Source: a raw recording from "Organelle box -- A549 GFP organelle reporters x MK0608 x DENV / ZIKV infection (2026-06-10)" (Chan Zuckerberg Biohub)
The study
Live A549 human lung adenocarcinoma cells, each well with one GFP organelle marker and one mCherry virus reporter, are imaged with or without dengue or Zika virus, and with MK-0608 (an inhibitor of viral genome replication) or its solvent DMSO.

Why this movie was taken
It is one of 16 fields of well D6 (Zika virus, MK-0608 30 µM); fields may overlap and are not independent replicates. Companion wells with this marker are Zika with DMSO, and uninfected with either. Top left: GFP-G3BP1 (stress granule marker), maximum projection that may not span the cells' depth. Top right: label-free phase, one plane. Bottom left: mCherry pAL17, a ZIKV translocation sensor; from general knowledge, such sensors are anchored in the endoplasmic reticulum and enter the nucleus once cut by the viral protease. Bottom right: merge, GFP green, mCherry magenta. Four frames, 0, 6, 12 and 18 h after the first; filming began a few hours after virus addition (exact delay and dose not given). 0.352 µm per pixel; gamma 0.7, bright parts can saturate; no bleaching, drift or focus correction. Cells can move, divide or detach unseen between frames.

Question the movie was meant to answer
In Zika-exposed cells given MK-0608, do the distributions of G3BP1 and the virus sensor, or the cells' appearance, change over 18 h, and if so how?

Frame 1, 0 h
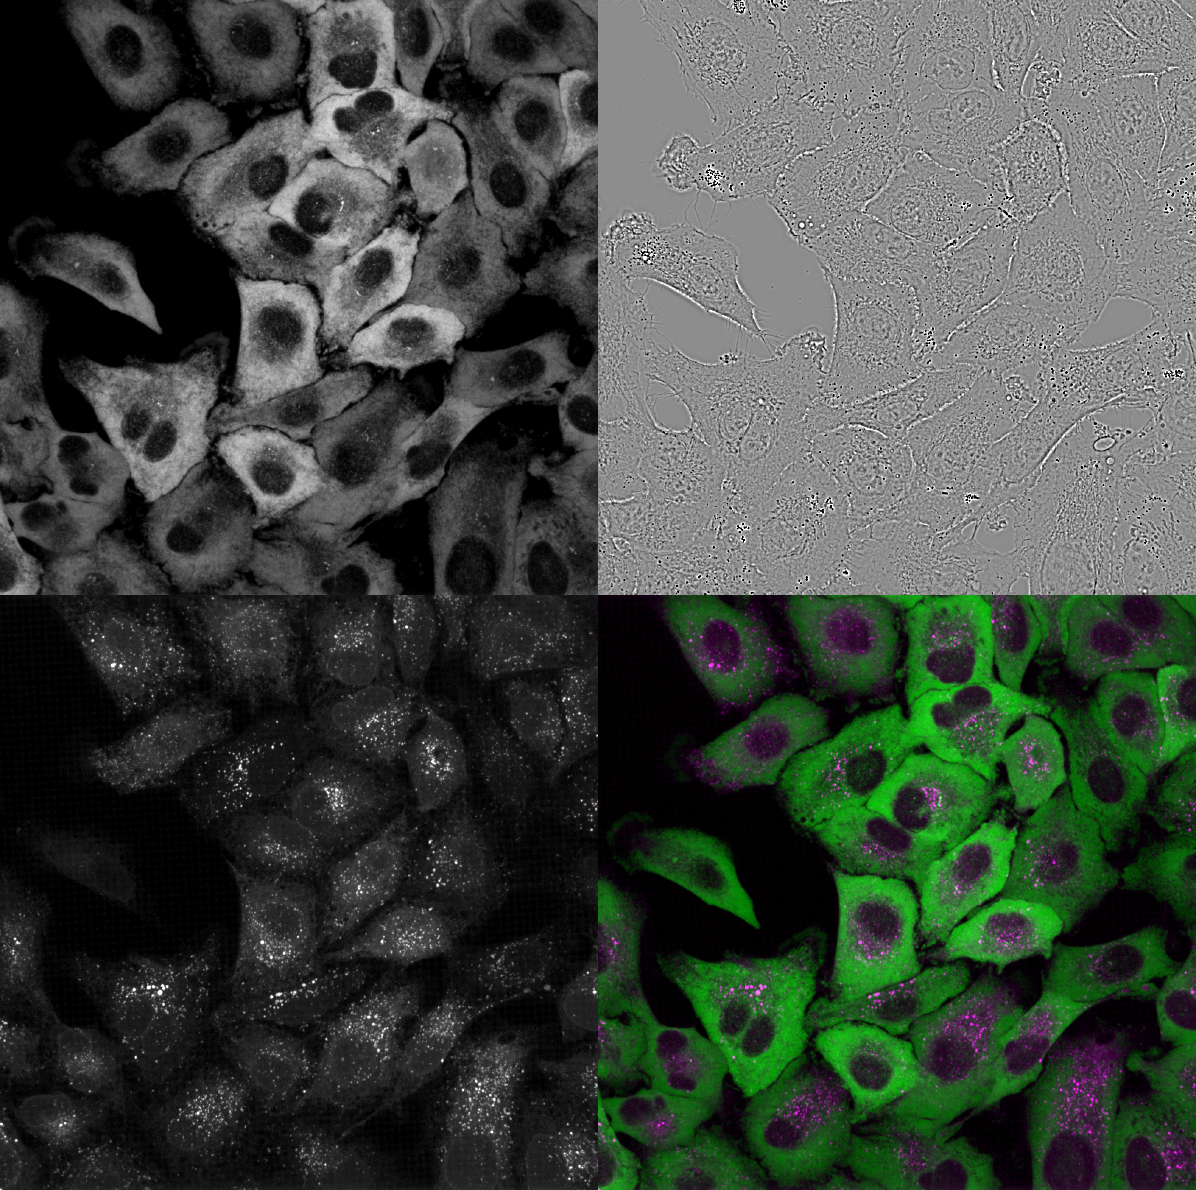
These A549 cells, spread as an epithelial sheet with gaps, carry two readouts of a Zika infection. G3BP1 is an RNA-binding protein that normally stays dispersed in the cytoplasm; when translation initiation stalls, it condenses with untranslated mRNAs into stress granules. The sensor is thought to sit on the endoplasmic reticulum, where flaviviruses translate and replicate, until viral NS2B-3 protease frees its mCherry to enter the nucleus. MK-0608, a nucleoside analogue, should block viral RNA synthesis, so little protease should build up. The film tests whether the cells then stay unstressed and the sensor uncut.

At this first time point the cells look largely unstressed. G3BP1 fills the cytoplasm evenly and is low in nuclei, with expression differing between neighbours. A few cells hold small bright specks beside the nucleus, too sparse and clustered to suggest a typical stress granule response; some may be vesicles. The sensor forms perinuclear puncta over a faint haze, and no nucleus clearly outshines its cytoplasm, so there is no clear sign of cleavage. The puncta are probably mCherry collected in lysosomes, which resists degradation there. Cells are flat and attached, several binucleate. Hours after virus addition, this could equally reflect early infection, so it does not yet show drug action.

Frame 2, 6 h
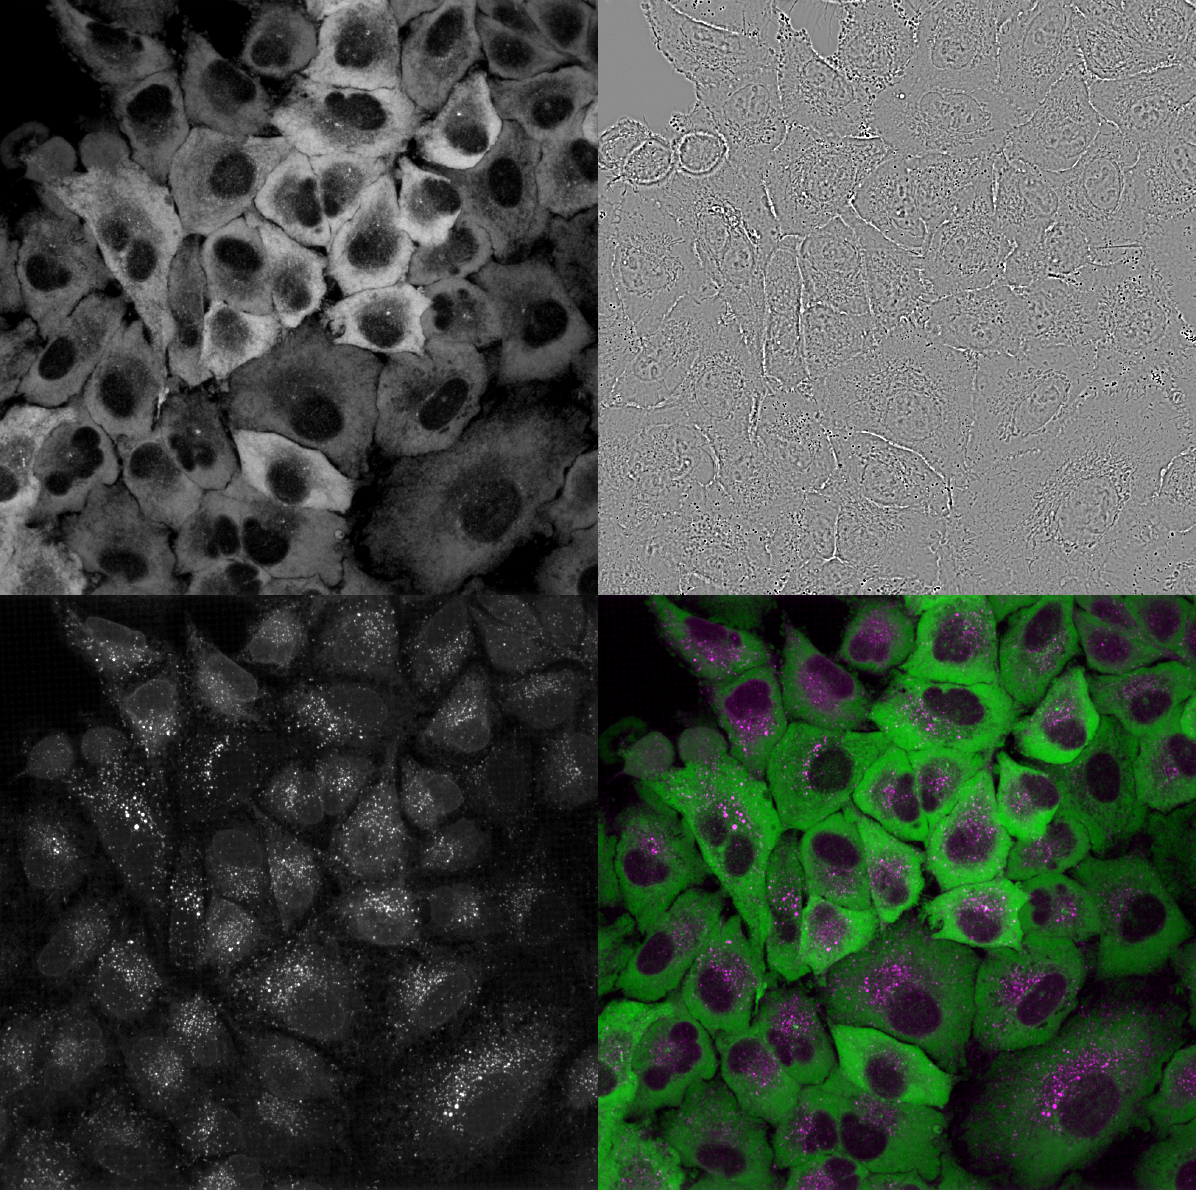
The A549 cells remain largely unstressed and motile. Cells now fill most of the gap on the left, packed more closely than before. Crawling, division or a field shift could all contribute, and few cells can be matched with confidence across six hours. G3BP1 still spreads evenly through the cytoplasm, with only the same sparse specks, which uninfected wells carry too. This argues against a widespread block in translation at the times sampled.

Two cells at the gap's edge have rounded up side by side, with G3BP1 no longer excluded from a nucleus. They are probably division products, though dying cells would look similar.

The sensor keeps its perinuclear puncta. Many nuclei show a faint rim and low fill, as some did at 0 h and as uninfected cells do. The rim fits uncut sensor in the nuclear envelope, which is continuous with the ER. Only about a tenth of the nuclei are twice as bright as their cytoplasm, barely more than in uninfected wells, so cleavage is not yet evident. In the Zika-DMSO well about a third reach that level by now, and a few cells there already hold G3BP1 granules. The virus is therefore active without drug, and the delay here fits MK-0608 holding back replication.

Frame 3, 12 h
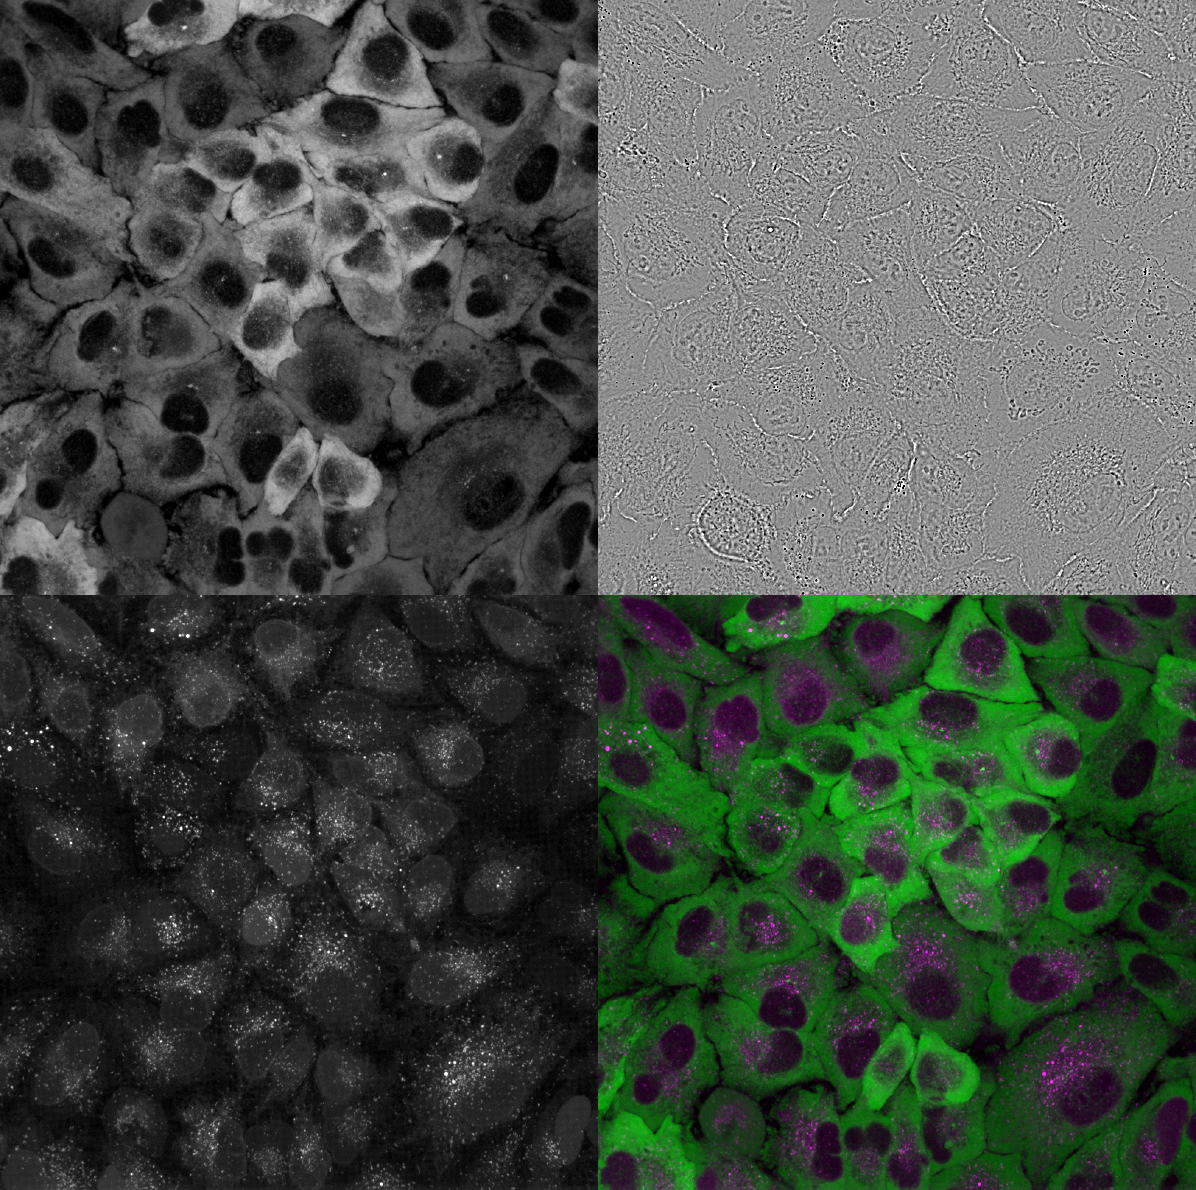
The A549 cells keep proliferating and close their sheet, while a minority may be starting to cut the sensor. Cells now occupy the former gap at the upper left, though crawling and division cannot be separated at this interval. Two small, strongly G3BP1-expressing cells lie side by side where one similarly bright cell was at 6 h, probably its daughters. Nearby, another cell has rounded up and G3BP1 fills it evenly with no nuclear exclusion, as expected once the nuclear envelope breaks down in mitosis; early death is less likely but possible.

G3BP1 stays diffuse, with only isolated specks, so translation is probably not broadly stalled. In the Zika-DMSO well many cells hold bright G3BP1 granules by this time.

The sensor remains mostly in perinuclear puncta, including in the very large cell recognisable in both frames, whose nucleus stays dim. Several other nuclei are now evenly filled, and roughly one in six is at least twice as bright as its cytoplasm. Uninfected wells show about one in twenty-five, so some of this is probably cleavage by viral protease rather than background. In the Zika-DMSO well more than half of the nuclei pass that level. Infection there is widespread, so sparse infection alone is an unlikely reason for the weak response here, and a delay imposed by MK-0608 is more likely.

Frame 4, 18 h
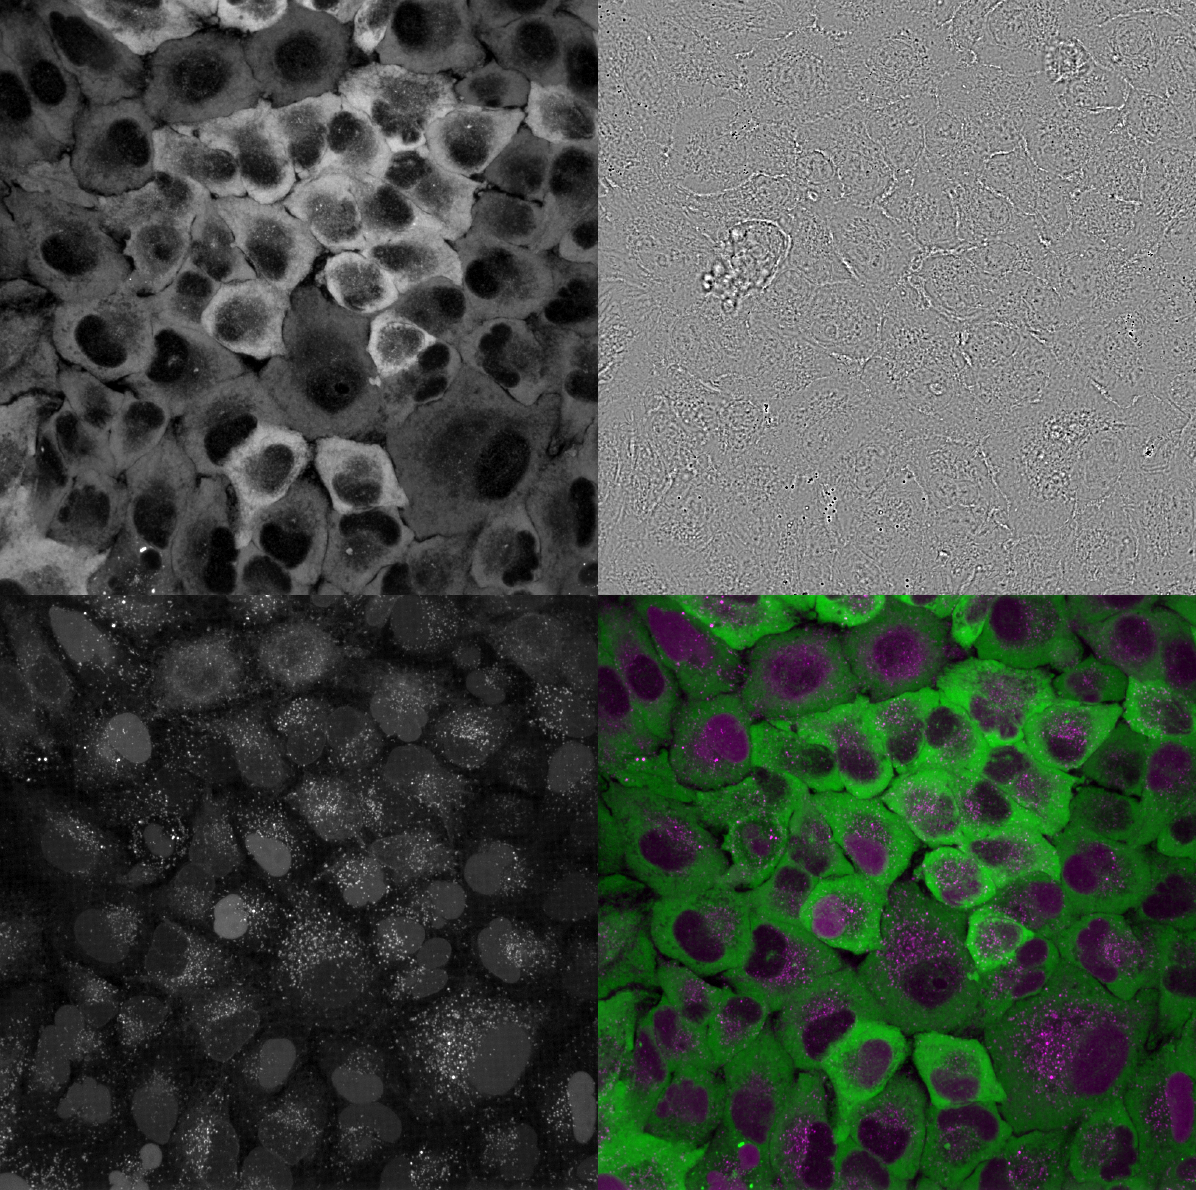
Sensor mCherry is now accumulating in the nuclei of many A549 cells, most likely because viral protease is cutting it. About two in five nuclei are at least twice as bright as their cytoplasm, against about one in fifty in uninfected wells, with or without the drug. The very large cell's nucleus has brightened about 1.7-fold since 12 h, while the broad cell beside it keeps a dim nucleus. The cytoplasmic haze has thinned, as expected if sensor leaves the ER, though perinuclear puncta persist. MK-0608 therefore seems to delay protease build-up rather than prevent it: the Zika-DMSO well passed this stage by 12 h, and its brightest nuclei now stand out more. Incomplete block is plausible, since reported half-inhibitory doses in Vero cells run from about 1 to 20 µM depending on the assay (PMC4862633).

G3BP1 stays diffuse in most cells. One flat cell at the sheet's lower edge holds a few large bright G3BP1 bodies and finer granules beside a lobed or fragmented nucleus, among the richest in sensor. Cells like this are common in the Zika-DMSO well, so these are probably infection-induced stress granules rather than debris of a dying cell.

A cell on the left, sharply outlined at 12 h, now blebs, suggesting death; its nucleus is evenly sensor-filled. The two bright presumed daughters have spread, supporting division.

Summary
Zika protease should build up only as the viral genome is translated and replicated. MK-0608 should limit this, leaving the ER-anchored sensor uncut. If translation initiation stalls, G3BP1 should leave the diffuse cytoplasmic pool for stress granules. At 0 h, G3BP1 was diffuse and the sensor sat in perinuclear puncta, probably lysosomal, over a faint haze. By 6–12 h, the A549 cells had packed into a nearly closed sheet. Rounded cells and a bright pair that later spread support continuing division. Nuclei at least twice as bright in sensor as their cytoplasm rose from none at 0 h to about one in ten at 6 h, one in six at 12 h and two in five at 18 h. The very large cell's nucleus brightened between 12 and 18 h; its broad neighbour's stayed dim, and puncta persisted. G3BP1 remained diffuse almost everywhere, except in one cell at 18 h with large bright bodies and a strongly sensor-filled nucleus. Sensor release therefore came late and in a subset of cells, largely without stress granules.

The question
Yes for the sensor, barely for G3BP1. The sensor moved into nuclei late, whereas uninfected wells, with or without drug, stayed at a few percent of nuclei throughout. This makes viral protease the likely cause, as in a published ER-anchored, protease-released reporter of similar design (PMC9640912). In the Zika-DMSO well the shift was well under way at 6 h, covered more than half of nuclei by 12 h and made brighter nuclei. G3BP1 also condensed there into bright granules in many cells, but in one visible cell here. Drug-treated cells thus look delayed and weakened rather than fully protected. Elsewhere, Zika-infected A549 cells phosphorylate eIF2α, a stress granule trigger, only after about 12 h of infection (PMC10653888), so granules might have followed later here. Most cells stayed flat and attached; one clearly blebbed at 18 h. Only single wells, with few fields, were compared, so viral RNA or antigen staining and replicate wells are still needed.

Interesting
1. The cell that blebs at 18 h shows no obvious G3BP1 granules, yet its nucleus is evenly sensor-filled, about 1.5 times its 12 h level. It may be an infected cell dying without stress granules, or dying for another reason. I am fairly sure of the blebbing and the fill, but not of the cause. Caspase-3 and viral antigen staining, with faster imaging, would test this.

2. Many cells have two nuclei or deeply lobed ones, from 0 h onward. Uninfected wells show them too, so much of this is probably a trait of the line, from failed cytokinesis or abnormal mitosis. In Zika-DMSO many nuclei are also indented around perinuclear G3BP1 bodies, so infection may add to it. DNA and lamin staining with counts in every well would separate the two.

3. The broad cell beside the very large one has a small G3BP1 ring within its nuclear outline at 18 h, not evident at 12 h. The very large cell has a fainter one at 12 h that is gone at 18 h, so such rings may be transient. Phase shows a small round body at the broad cell's ring, so it may be cytoplasm folded into the nucleus, or a vacuole above or below it. I am fairly sure of the rings, but not of their location. A full z-stack with lamin and ER markers would decide.

